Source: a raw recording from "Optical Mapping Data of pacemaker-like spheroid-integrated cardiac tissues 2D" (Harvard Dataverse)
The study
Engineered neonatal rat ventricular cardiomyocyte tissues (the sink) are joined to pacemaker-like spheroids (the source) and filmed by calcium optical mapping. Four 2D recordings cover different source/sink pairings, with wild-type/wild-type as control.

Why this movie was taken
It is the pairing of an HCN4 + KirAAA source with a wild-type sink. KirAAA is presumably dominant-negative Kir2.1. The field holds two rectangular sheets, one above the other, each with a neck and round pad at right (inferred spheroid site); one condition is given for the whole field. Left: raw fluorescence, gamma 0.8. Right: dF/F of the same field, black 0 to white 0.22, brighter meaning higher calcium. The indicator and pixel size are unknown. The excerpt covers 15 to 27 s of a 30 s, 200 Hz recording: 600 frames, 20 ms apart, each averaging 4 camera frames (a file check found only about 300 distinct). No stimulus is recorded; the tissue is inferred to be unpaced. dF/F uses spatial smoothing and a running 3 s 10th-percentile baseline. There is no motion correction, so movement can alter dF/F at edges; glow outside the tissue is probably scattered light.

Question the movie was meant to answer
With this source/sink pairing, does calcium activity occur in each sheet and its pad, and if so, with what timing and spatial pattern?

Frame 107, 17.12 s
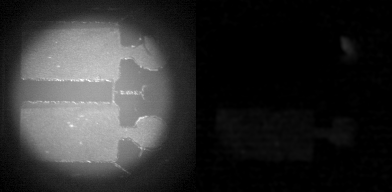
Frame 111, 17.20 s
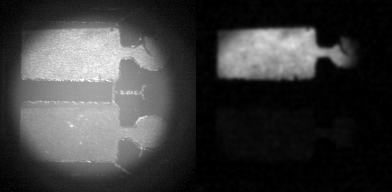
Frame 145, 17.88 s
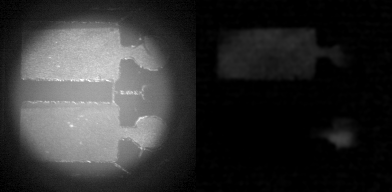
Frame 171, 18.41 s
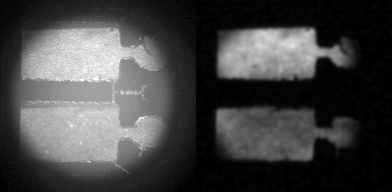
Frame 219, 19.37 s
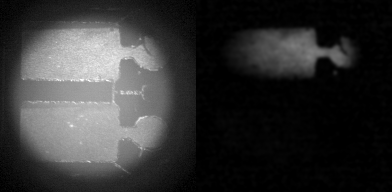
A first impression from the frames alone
The leading site moves from the outer oval to the main pad body as the acceleration levels off. Seen: the outer oval rises alone at 17.12 s and, in the notes, leads through beat 7. From beat 8 the main body fires as early, and at 24.48 s about one frame earlier. Inference: two pacemaker groups separated by a weakly coupled seam may compete, and most of the acceleration occurs while the oval leads. Leadership passes at about the time the cycle stops shortening, so the handover may mark a change in which group sets the rate. Pacemaker-site shifts with rate are known in the sinoatrial node; seeing one inside an engineered source would be unusual. The oval's weak dF/F makes its onset uncertain.

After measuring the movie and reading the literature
Beat's starting point moves across a heart-tissue pad
In one lab-made piece of rat heart tissue that speeds up on its own, the first 7 of 14 beats start at the top of the small pacemaker pad, while the next 6 start at its bottom edge and the last starts at both ends nearly together.

Neonatal rat heart cells form a sheet with a neck and a pad thought to hold an HCN4 + KirAAA pacemaker spheroid. The upper tissue beats with no recorded pacing; its cycle shortens from 1333 to 670 ms, then lengthens to 697 ms. What cannot be tested here comes first: spheroid position, membrane voltage, intrinsic rate of each part of the pad, and what uncoupling would do.

What is seen is one change of starting place, in one pad. The oval above the seam leads the lower margin in 7 of 7 beats 1-7, by 20-34 ms. The margin leads in 6 of the next 7, by 7-14 ms, and beat 14 is a tie. Plain horizontal bands, drawn without the timing maps, give the same result. The bright pad body changes order too: its margin goes from within 5 ms of its centre to 15-18 ms ahead. Motion, frame averaging, sampling phase and baseline processing do not produce it.

Several measurements narrow the first reader's wording. Averaged as a whole, the main body never leads the oval. A broader lower-pad region leads in only 4 beats. The new site is thus a strip at the lower margin. The handover falls while the cycle is still shortening (748 to 680 ms), with 88% of the shortening before it. As the rhythm slows again, only the oval's timing returns; order inside the body does not.

The best account is two mutually entrained sites, with the earlier one leading. From beat 8 both ends of the pad tend to fire before the tissue between them, strictly so in 3 of 7 beats, and at beat 8 the margin's interval is 686 ms against the oval's 714 ms. The seam delays activation, and excitation turns round its open end. One hidden driver with a changing breakthrough remains possible. That the margin sets the rate, or that rate rather than time causes the change, is inference: order and cycle length correlate overall but not significantly within the late beats.

It repeats in 0 of 3 other movies, none of which has a comparably accelerating pad; two HCN4 pads keep their order over 18 and 21 beats. The record does not mention it and no source paper was found. Rate-linked jumps between two competing sites are known in the atria, and neonatal rat monolayers switch initiation sites within 30 s. What is left as new is one instance inside an engineered source.

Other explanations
1) One hidden driver (out of focus or beyond the dim edge) with changing breakthrough: about 20%. For: spheroid unmarked; sheet-to-pad delay doubles, 27 to about 53 ms, so conduction changes. Two early ends do not exclude it. Against: opposite ends lead, with unequal local intervals at beat 8.
2) Unrecorded influence (temperature, flow, light, stretch) acting with time rather than rate: about 10%; compatible with two sites. For: acceleration has no recorded cause; margin-centre order does not revert as the rhythm slows; at matched cycles beat 8 (701 ms) and beat 14 (697 ms) differ, +8 and +0.6 ms. Against: lower sheet stays at 1.90-2.02 s; the oval's timing partly returns.
3) Calcium lagging voltage in the oval at short cycles, with no change of electrical origin: about 4%. Voltage was not recorded. Against: oval rise (20-50%) does not slow, 18-25 ms early and 15-20 ms late; order in the bright body also changes. The margin's rise is a little slower late (15-21 against 12-17 ms).
4) Noise, motion, smoothing, sampling phase or scattered light: about 1%. Against: checks.

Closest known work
Nearest opened: PMC7770336 (passages): in rat and human right atrium the leading site jumps between two competing regions as acetylcholine or isoproterenol changes the rate. Same: beat-by-beat, rate-linked jump between two sites. Differs: native tissue, voltage dye, drugs.
PMC4452796 (passages): in 30 s calcium maps of neonatal rat monolayers, several spontaneous sites take turns. Same cell type and switching; no engineered source and, in passages read, no smooth acceleration.
PMC6864514 (passages): TBX18 spheroids joined to neonatal rat monolayers; nearest preparation. Beats classed as source or sink; asynchronous cells in spheroids; in passages read, no handover between sites of one source.
PMC10750401 (abstract opening only): model with low-rate and high-rate leading modules. PMC5684290 (abstract opening only): model in which the steadier cell leads.
Left as new: one handover inside one engineered pad during unprompted acceleration.

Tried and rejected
Duplicate frames or 40 ms effective sampling: absent. Rigid motion: at most 0.08 px. dF/F baseline and smoothing: raw panel agrees. Four-frame averaging and sampling phase: simulated by re-averaging the movie traces, no sign change; native 200 Hz data were not available. Map-chosen region: repeated with plain bands. Thresholds 20, 35, 50%, trace matching and steepest slope compared. My earlier reading of beat 7 as a fusion beat was rejected by the two-ended test. A bright spot below the pad (frames 201-263) ends before the handover. The excerpt covers 12 of 30 s: it could hide earlier or later switches, but could not create this one.

